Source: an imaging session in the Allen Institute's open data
# Deep visual cortex in a mouse that brakes to answer

This mouse did its visual task at a run. It covered about 1.1 km in an hour, and whenever it caught a change in the picture in front of it, it braked hard and licked for water. That habit shaped its visual cortex from one second to the next. The deep excitatory cells recorded here lost half their visual response during these stops. A smaller group, which signals a picture in the blank interval after it disappears, depended on running even more. So the circuit described a picture poorly just after the mouse had correctly reported it.

The circuit also remembered pictures for much longer than the task required. A picture seen half a minute earlier still evoked a weakened response when it returned, and the mouse was more likely to overlook it.

## The circuit and the experiment

Primary visual cortex (V1) receives signals from the eye through the thalamus. Its excitatory cells respond to particular patterns, and local inhibitory cells adjust those responses according to recent stimulation and the animal's state. The 127 cells here lay 375 µm deep in V1, nominally near the top of layer 5, which sends output to other cortical areas and to structures below the cortex. They came from one 104-day-old male mouse in the Allen Institute's Visual Behavior project.

The cells carried the calcium indicator GCaMP6f and were imaged 31 times a second. Their activity appears as a percentage rise in fluorescence (ΔF/F), and cells that never lit up went uncounted. The surrounding mesh of axons and dendrites, the neuropil, gave a strong signal of its own. It has been subtracted from the cells and is treated separately, as a rough measure of pooled local input and output.

One of eight natural images flashed for 250 ms, followed by 500 ms of grey, and repeated until another replaced it. Licking 150 to 750 ms after a change earned water, and a premature lick postponed the change. Occasionally a flash was omitted. Five minutes of grey screen came before and after the task, and a short film ended the session. The mouse had learned the task with other pictures, and this was its third session with these.

It ran for 86% of the task, at a median of 31 cm/s. It caught 161 of 201 changes but also licked at about 14% of repeats. On successful trials its speed had halved by 0.26 s, well before the lick at 0.43 s. The 40 misses were of three kinds. On 16 the mouse braked normally but licked just too late, on 15 it ran straight on, and on nine it was already standing still. The first two kinds help to separate seeing, stopping and reward.

Below, a response of 1 means the average response to an ordinary repeat, the fifth or later flash of an image. Uncertainties are standard errors.

## 1. Some cells signal the picture, others its disappearance

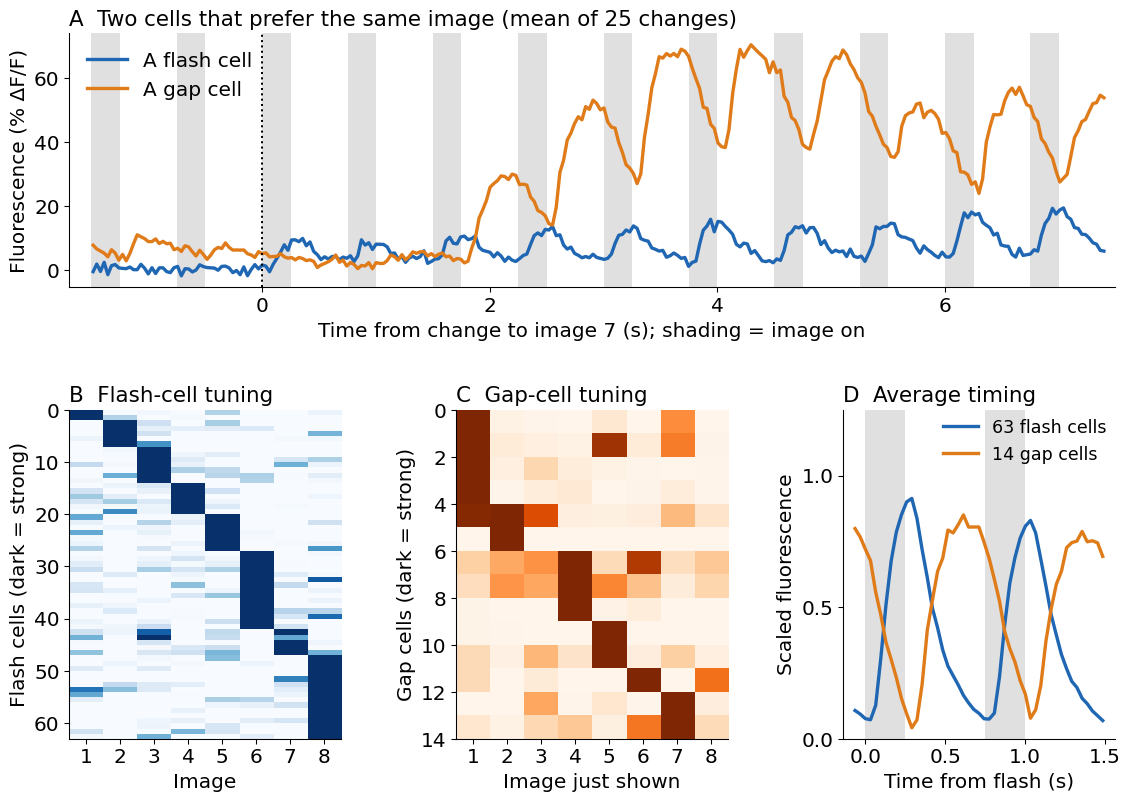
Half the cells, 63 of 127, responded to a flash with a reliable rise of at least 1.5% ΔF/F. These "flash cells" reached half their peak about 140 ms after the image appeared. They were selective: 52 met that standard for only one of the eight images. The second-best image typically evoked 28% of the best response, or about half if less neuropil is subtracted. Only three or four of the 127 cells gave a detectable calcium event on a typical repeat. Even so, while the mouse ran, the population identified the image on 95% of held-out flashes, where chance is 12.5%.

Fourteen cells, 11% of the total, met the same standard during the grey interval. The activity of these "gap cells" was centred 140 to 360 ms after the image vanished. They too were selective, with ten reaching the standard after just one image. Panel A shows the strongest. Six cells belonged to both groups, answering the arrival of one picture and the departure of another.

Gap activity was more than the fading glow of a flash response, because fluorescence rose anew. In 12 of the 14 cells it did so even without neuropil subtraction. New calcium events in the gap identified the preceding image 67% of the time, and the gap cells alone managed 58%.

These cells did not hold the image for long. When a flash was omitted, their activity in the following gap fell to about 30% of normal. The likeliest mechanism is an offset response. Removing a picture reverses its local contrasts, and may release cells from inhibition that the picture had imposed.

## 2. Stopping halves the visual response within a second

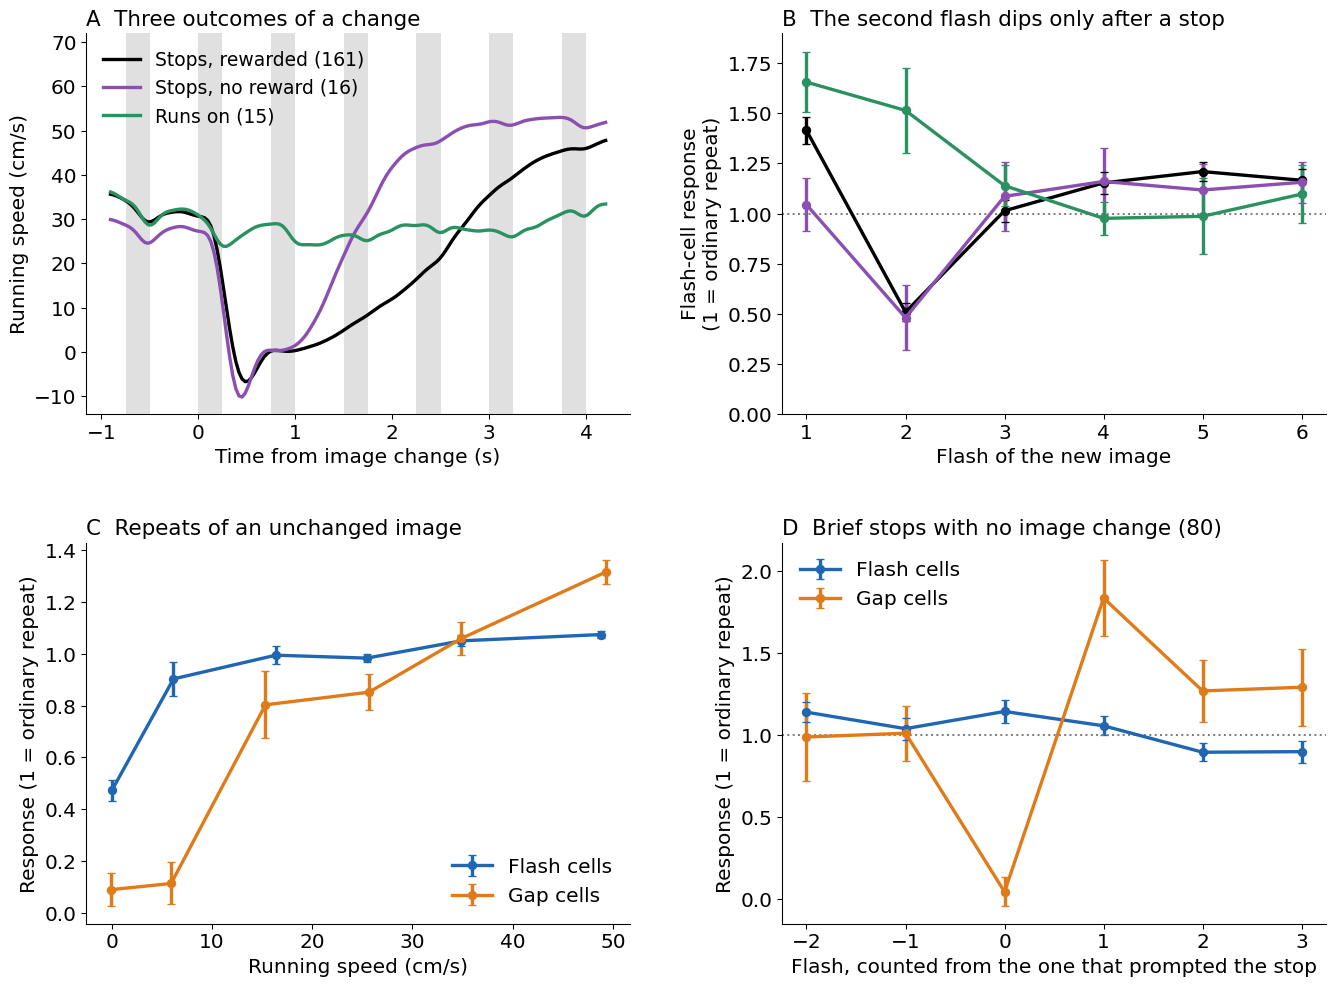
After a detected change, flash cells responded to the first flash of the new image at 1.41 ± 0.07 and to the second at only 0.51 ± 0.04. By the third they were back to 1.01. The dip was widespread: 57 of the 63 cells responded less to the second flash than to later ones. Activity summed over all 127 cells also halved, and the population identified the image only 60% of the time.

This looks like strong adaptation, or like an effect of reward, but the misses argue against both. When the mouse braked and got no water, the second response was just as small, 0.48 ± 0.16. When it ran on, there was no dip, and the response was 1.51 ± 0.20. Most of those run-on trials involved one image, but the contrast held for that image alone: 0.52 after stopping and 1.37 after running on (13 and 10 trials, p = 0.0002).

Flash cells also weakened when the mouse stood during repeats, which it did mostly in the task's last ten minutes. Their responses fell to 0.47, and to 0.45 if it was not licking. The dependence on speed was almost a switch (panel C). Responses had reached 0.90 at a walk of 6 cm/s and rose only to 1.07 at 49 cm/s.

These pauses did not quieten the whole circuit, however. Flash cells were identified mostly during running, and activity outside their preferred responses did not fall, so calcium events summed over all 127 cells dropped only to 0.85 ± 0.07. The population was nonetheless much less informative, identifying the image 49% of the time.

Pupil area differed by less than 1% between the first and second flashes. The eye stayed open and its average position barely moved. The running effect also survived allowance for brain motion and time in the session. The pupil is slow, though, so a rapid fall in arousal remains possible.

Running is well known to increase visual responses in mouse V1. One proposed route runs through VIP interneurons, which inhibit other inhibitory cells, although that account is incomplete when images are present (Pakan and colleagues, eLife, 2016; Dipoppa and colleagues, Neuron, 2018). This session shows how quickly the benefit can be lost and regained. It also shows that in an animal that stops to answer, much of the apparent adaptation after a change can come from the stop.

## 3. Gap cells depend on running even more

Gap responses were 0.1 to 0.2 when the mouse stood, 0.8 at 15 cm/s and 1.3 at 49 cm/s. Unlike flash responses, they were still weak at a slow walk and kept growing at high speed.

The mouse's mistakes revealed how fast this control works. On 80 occasions it braked to a halt and licked at an unchanged image (panel D above). The flash response, already under way, was normal. The gap response a few hundred milliseconds later collapsed to 0.04 ± 0.09, or to between 0.3 and 0.4 when measured by calcium events, although two strong gap cells were largely spared. In the next gap, as the mouse accelerated, it overshot to 1.8. Licks made without much slowing left it nearly intact, at 0.8 to 1.0.

Running alone did not drive these cells. When the mouse ran in front of a steady grey screen, the median gap cell showed 2% of its usual gap activity. A plausible explanation is that image offset supplies a weak input, which crosses threshold only with the added excitation that accompanies running.

Gap cells were also silent after real changes, but stopping cannot be the only cause. In the first gap after a detected change, new activity identified the image 12% of the time, which is chance, and responses returned with the third flash. Yet when the mouse ran through a change, the first three gaps still drew only a tenth to a third of the response to repeats at the same speed, depending on the measure (p < 0.01). Those 15 trials test only a handful of cells, but these seem to need several repeats to build up.

## 4. A change recruits weak responders, while other cells prefer repetition

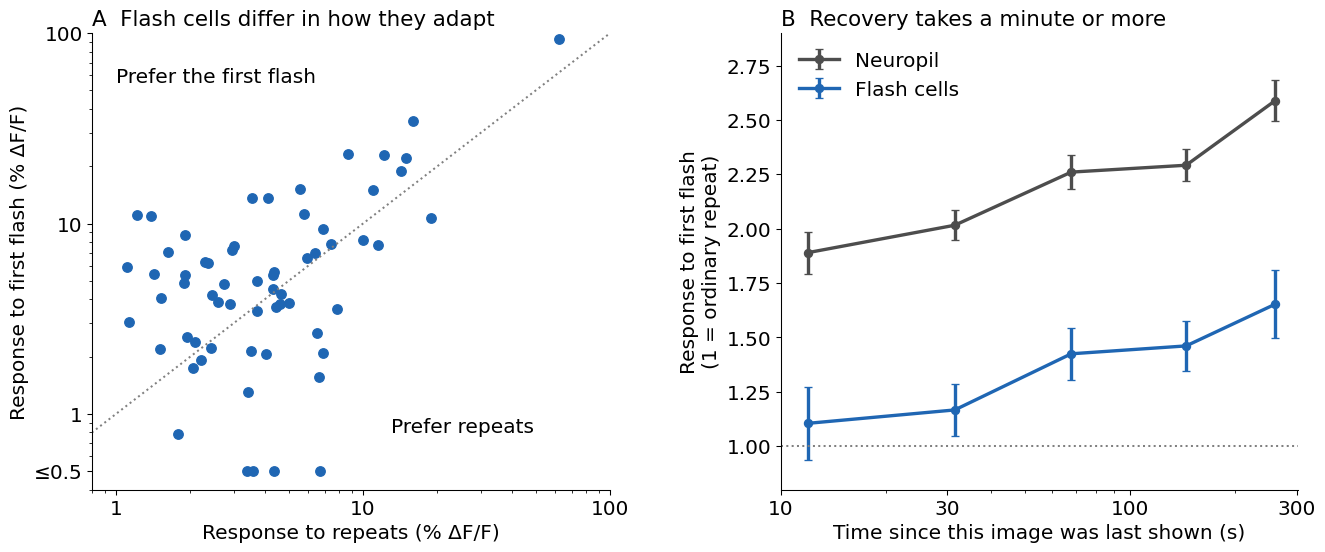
With the mouse running at flash onset, a new image evoked 2.2 times the repeat response in the neuropil but only about 1.4 times in flash cells. The cellular figure ranged from 1.2 to 1.7 across most measures, but reached about 3 for calcium events with the neuropil largely left in.

That modest average hid opposite behaviours (panel A). Nineteen flash cells responded more than twice as strongly to the first flash as to repeats. Twenty-three responded less to the first flash, 12 of them significantly. This second count is the less certain, falling to 11 without neuropil subtraction. Each cell's tendency was stable across independent halves of the trials (rank correlation 0.78).

Weak responses gained most from a change, about 1.8-fold, whereas strong ones gained 1.2- to 1.3-fold. The number of detectably active cells rose by about half. A change thus briefly widened the active group, and repetition narrowed it to a core that kept reporting the image.

In the upper layers of V1, pyramidal cells likewise divide into those that weaken and those that strengthen during sustained stimulation, depending on their balance of input from parvalbumin and somatostatin interneurons (Heintz and colleagues, Nature Communications, 2022). A similar balance may operate at this depth, but inhibitory cells were not recorded here.

## 5. A picture leaves a trace for a minute or more

The response to a change depended on when the incoming image had last been seen (panel B). If it had been shown within the previous 45 s, flash cells responded at 1.14, little more than to a repeat. After longer absences they responded at 1.50 (59 and 130 changes). The neuropil response climbed from 1.9 after absences under 20 s to 2.6 after absences over 200 s.

In both signals, each doubling of the absence added about 0.12 (± 0.04 in cells, ± 0.02 in neuropil), after allowing for image identity, running, pupil size and time in the session. The trace belonged to the returning picture and survived the other pictures shown in between. Which image had just been replaced made no detectable difference.

The mouse's behaviour showed a matching effect. It ran straight through 11 of 58 changes to a recently seen image (19%), but only 3 of 129 changes to one absent for longer (2%). For the image it overlooked most often, the counts were 8 of 11 and 2 of 13. These are few trials, and the 45 s boundary was chosen after seeing the neural data, but the trend held within images without any boundary (p = 0.003).

A published model explains this task with synapses that weaken with use and recover with a time constant of 1.5 s (Hu and colleagues, PLoS Computational Biology, 2021). Such synapses would have recovered long before these images returned. The circuit here needs an additional, much slower process. Slow synaptic recovery and a build-up of image-specific inhibition are both candidates, and either could lie upstream of these cells.

## 6. The early response reports the change, but does not explain false alarms

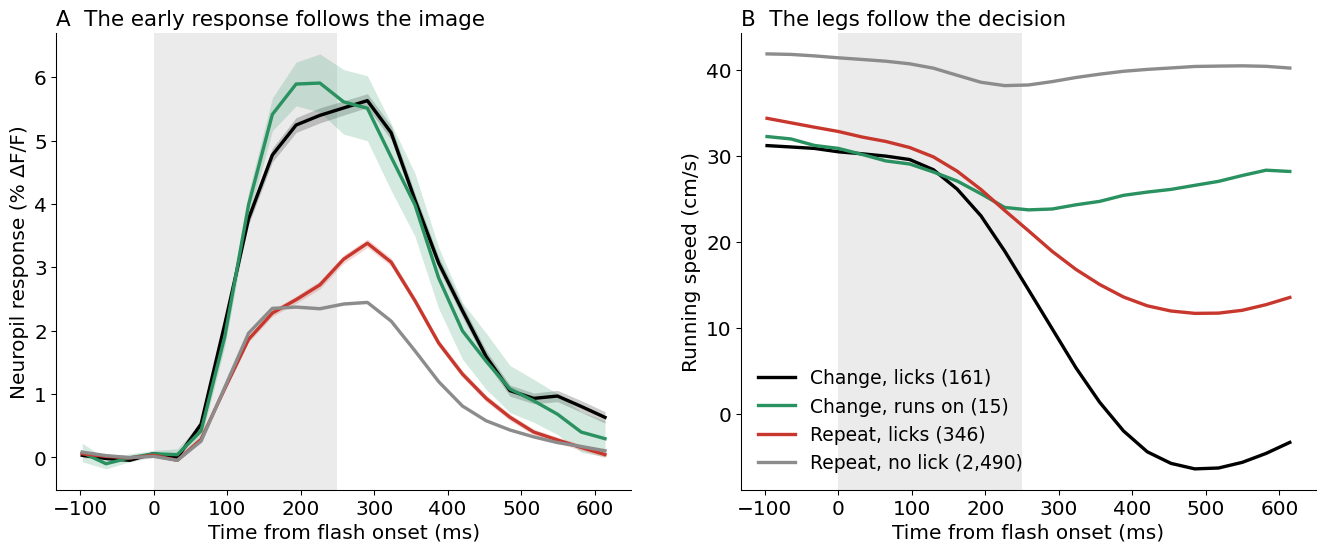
Between 90 and 180 ms after flash onset, the neuropil response was 2.05 on detected changes. Scaled to each image's usual response, it ranked a change above a repeat 97% of the time. It was only a little smaller, 1.81, when the mouse ran on. Indeed, the image responsible for 11 of the 15 run-on trials evoked the largest neuropil change response of all eight, which lifts the green curve in panel A. A large response in this patch of V1 did not guarantee an answer, so weakened responses here need not be why recent pictures were overlooked.

Nor did false alarms begin with a response that resembled a change. The early neuropil signal was 1.01 on 346 repeats that drew a lick and 1.02 on those that did not. Flash cells were equally uninformative. The neuropil traces separated only after about 200 ms, when braking had begun, so that late excess may reflect the movement. The mouse was already running more slowly before these flashes, at 34 against 42 cm/s, which suggests that it was preparing to answer.

Omissions told a similar story. The mouse licked during only 1 of 87 omitted flashes but at 52 of 105 flashes that followed an omission, a pattern also reported by Hu and colleagues. The early neuropil response to the returning image was raised, as recovery from adaptation predicts. Yet it was the same whether the mouse licked or not (1.25 and 1.28). The omission itself produced no population burst, although a few cells showed a small, slow rise.

The step from sensory evidence to action probably occurs elsewhere, or draws on far more cells than this field contains.

## 7. Cells that share a picture share little else

Cells preferring the same image were no closer together than other pairs, at 146 against 147 µm on average. Their responses fluctuated together from flash to flash, but only faintly, with a correlation of 0.012 against 0.000 for other pairs, rising to 0.03 on flashes of the image they shared. Across all cells, shared fluctuation was 0.024 within 25 µm, where optical mixing may contribute, and 0.002 beyond 50 µm.

On the grey screen, cells with the same preferred image were no more correlated than other pairs. Spontaneous correlations bore a slight resemblance to the shared fluctuations during the task (r = 0.14 and 0.19 for the two grey periods) and almost none to similarity of tuning (0.06 and 0.05). There was no sign that the image groups were being replayed, though such sparse activity could hide weak replay.

Running without a picture left the circuit quiet. In the first grey period the mouse ran almost continuously, yet activity was 22% of the task level. In the last it stood still, and activity was 54%. The two periods were an hour apart, so thirst, experience or a slight change of focus could explain the difference as well as running could.

The closing film drove 2.3 times as much activity as the task, with a much wider pupil, and it ranked the cells quite differently. A cell's activity in the task did not predict its activity in the film (rank correlation 0.00), although each ranking was stable within its own period (0.81). Cells silent in both went uncounted, which may hide some agreement. The film reliably drove 25 of the 56 cells that were neither flash nor gap cells, about the same share as among the other 71, of which it drove 33. Many quiet cells had probably not been shown a pattern that suited them, though the film also brought motion and perhaps greater arousal.

## What this session adds

In this patch of deep V1, a cell's response depended on which picture appeared or vanished, how long ago that picture was last seen, and whether the mouse was moving at that moment. These influences spanned a few hundred milliseconds to minutes, and each was large.

The evidence comes from one plane in one mouse. The animal chose when to stop, so stopping cannot be fully separated from the shift of attention that goes with it. Calcium imaging also misses some spikes, which exaggerates sparseness. The most direct prediction is that a mouse which answers without breaking stride should show no dip at the second flash, but should still respond weakly to a picture it saw half a minute before.

